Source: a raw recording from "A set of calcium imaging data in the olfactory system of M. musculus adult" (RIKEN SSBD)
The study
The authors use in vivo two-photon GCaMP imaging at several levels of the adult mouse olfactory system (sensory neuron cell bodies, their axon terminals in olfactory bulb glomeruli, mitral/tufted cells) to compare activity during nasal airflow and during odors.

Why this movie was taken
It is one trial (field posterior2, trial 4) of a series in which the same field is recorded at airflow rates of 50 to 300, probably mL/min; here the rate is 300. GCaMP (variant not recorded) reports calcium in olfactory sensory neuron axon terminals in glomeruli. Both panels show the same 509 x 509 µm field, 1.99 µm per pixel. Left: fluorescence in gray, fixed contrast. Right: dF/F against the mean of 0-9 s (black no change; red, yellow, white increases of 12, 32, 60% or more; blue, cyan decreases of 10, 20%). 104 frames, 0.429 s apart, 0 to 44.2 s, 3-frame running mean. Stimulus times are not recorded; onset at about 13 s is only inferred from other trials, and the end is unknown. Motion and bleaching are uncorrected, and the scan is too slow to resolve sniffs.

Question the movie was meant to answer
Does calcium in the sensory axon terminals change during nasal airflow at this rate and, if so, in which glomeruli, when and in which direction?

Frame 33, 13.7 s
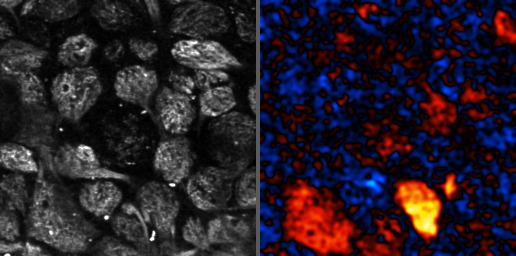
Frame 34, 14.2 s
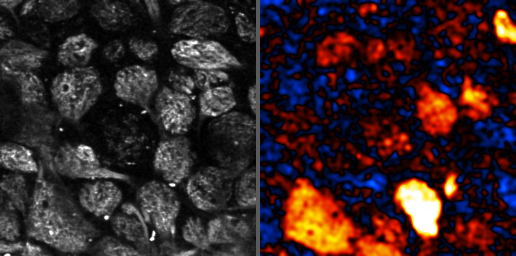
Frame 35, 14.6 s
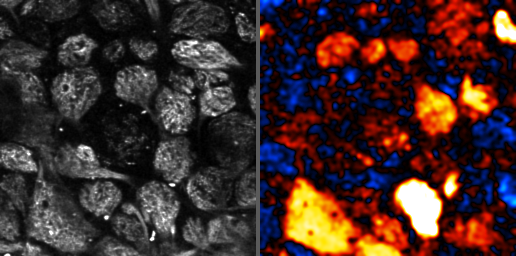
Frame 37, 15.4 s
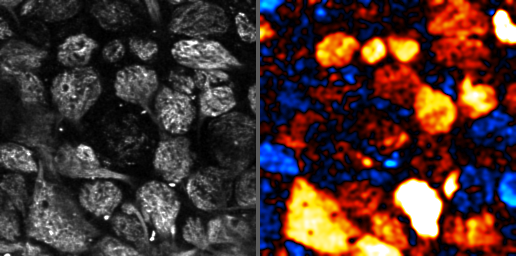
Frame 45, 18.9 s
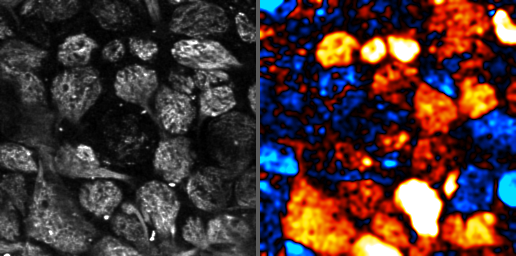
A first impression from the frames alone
Fast-on, adapting glomeruli and slow-on, holding, long-tailed glomeruli may form two response classes. Seen: the strand-side and lower-left glomeruli rise first, peak early and lose much of their rise while the drive continues. The two strong upper-row ones start later, climb to about 16-19 s, hold, and decay over many seconds. The third upper-row glomerulus starts with this pair but falls quickly after 24 s, so the classes do not follow position or onset alone. Inference: slow onset together with a slow tail would suit an odor trace absorbing into and leaving mucus, or a long-lived ciliary signal, whereas fast changes would suit direct pressure sensitivity. This could offer a way to separate pressure from contaminating odor. Receptor-dependent adaptation and saturation of GCaMP are alternatives.

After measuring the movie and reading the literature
Slower-starting glomeruli fade less during steady airflow
In one mouse, smell-nerve endings that brighten more slowly when air flows through the nose tend to fade less while the air keeps flowing, with a clear exception, and whether they form two kinds and why they differ remain unknown.

Tests that fail or are missing come first. No filtered-air, no-flow or odor control could be tested, so the odor-versus-pressure reading is untested. Two classes are neither shown nor excluded: a mixture model barely prefers two groups, with low power for 16 regions. A fit meant to separate slow rise from weak adaptation could not do so. One dim glomerulus starts early, yet holds fully and has a long tail, against the proposed rule.

What is seen is narrower. During airflow at rate 300, the lower-left and strand-side terminals reach half their peak at 14.26 and 14.43 s and keep 36% and 62% of it near the end of the drive. The two strong upper-row glomeruli reach half at 15.20 and 15.27 s and keep about 92%. One of the pair, U2, also lags a corner glomerulus at similar height by 0.30-0.60 s in 6 of 6 movies, so scan order does not explain its lag. The other, U3, lags by only 0.09 s at rate 100, less than a frame.

Across all 16 regions, half-rise time and hold, measured in different trial halves, correlate at 0.67-0.80; within single movies the correlation is positive in 6 of 6 (0.50-0.84), weakest at rate 100. My first value of 0.93-0.95 came from 14 regions that left out the exception. Automatic regions gave 0.49-0.66 at rates 200-300 and 0.08 at rate 100, and pixels 0.53.

The upper pair's tail is present in 6 of 6 movies, and the third upper-row glomerulus lacks it in 6 of 6. Whether tail and hold are related is unresolved (rho -0.08, interval -0.63 to 0.56). The most adapting glomeruli dip after the drive and partly recover, so they too can carry late signal.

Could processing have made this? The display's running mean over three frames blurs onsets but acts on all regions alike. Drift is at most 0.3 pixel. Smaller regions and local background subtraction leave the correlation in place. Normalizing to the peak couples the two measures: simulated adaptation alone moves half-rise by 0.2-0.4 s of the 1 s range. Slow integration alone may also make a response look as if it holds.

I favor sensory-neuron kinetics at about even odds; odor traces and circuit feedback remain open. A fixed threshold is crossed by U2 at similar times at rates 100, 200 and 300, only weak evidence against odor delay. The nearest paper I opened, PMC6768483, reports glomerulus-specific timing and air-driven input. What may be new is the rise-hold ordering under sustained airflow, in one field; the probable source paper could not be read.

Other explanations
1. One slow-integration property makes a trace both rise late and look non-adapting; 0.4 as the reason for the correlation, and compatible with the best explanation. For: fits give longer rise constants to U2, U3 and LRt without less adaptation. Against: fits hit bounds.
2. Odor trace absorbing into and leaving mucus, 0.2. For: U2/U3 tail. Against, weakly: U2 crosses dF/F 0.2 at 14.20, 14.15 and 14.24 s at rates 300, 200 and 100; U1 and LRt are slow without a long tail. Filtered air, the needed test, was not available.
3. Metric coupling: an adapting trace peaks early, shortening t50. Simulated size 0.2-0.4 s of a 1 s range, so a part but not all.
4. GCaMP saturation, 0.05. Strand and UR (dF/F about 2.8) adapt; LRt (0.55) holds.
5. Scan-row timing, 0.02 as main cause. It adds about 0.3 s to upper-versus-lower gaps if the scan runs downward; U2 vs UR survives.
6. Circuit feedback onto terminals, 0.2. Not tested.
7. ROI spill-over or neuropil, 0.05. Smaller ROIs and local background subtraction leave the 16-ROI result at rho 0.66-0.83.

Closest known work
Nearest opened: PMC6768483 (Baker et al. 2019; passages). Same: mouse sensory-input glomeruli with glomerulus-specific timing, some driven by clean-air flow or pressure. Differs: the passages read do not relate rise time to hold during sustained airflow.
- PMC6597857 (passages): latency, rise and duration vary among cell types including sensory neurons for single odor inhalations. Differs: odor, brief inhalation.
- PMC13116878 (passages): about half of glomeruli respond to airflow with differing amplitude (citing earlier work). Differs: no kinetics found in the passages.
- PMC3027679 (passages): nasal flow changes rat bulb output. Differs: not sensory input.
- PMC4585128 (methods passages and abstract): habituation to long odor reflects reduced peripheral input. Differs: odor.
- PMC7335155 (passages): odor mixtures in sensory neurons. Differs: not airflow kinetics.
- PMC3240484 (abstract opening only): glomerulus-specific rise times, latencies and durations in earlier work.
- PMC6674558 (Spors 2006): not available, a lead only.
Left as possibly new: the rise-hold ordering during sustained airflow, in one field.

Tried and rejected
- The first 14-ROI set excluded dk and R2; adding them weakened the result, and the 16-ROI values are now the headline.
- My earlier claims that two classes are ruled out, that the tail is independent, and that rise speed and adaptation vary as two linked properties are withdrawn: low power, wide interval, and an unidentifiable fit respectively.
- Automatic segmentation mixed glomeruli and gave t50-hold 0.49-0.66 at rates 200-300, 0.08 at rate 100, and t10-hold from -0.04 to 0.46.
- Pixelwise t50-hold across halves was only r 0.53.
- Features from the main half predict half-fall time weakly at rates 200 and 100 (t50 vs half-fall 0.63 and 0.41).
- MR in trial 300_1 falls below baseline, so its offset values are unreliable.

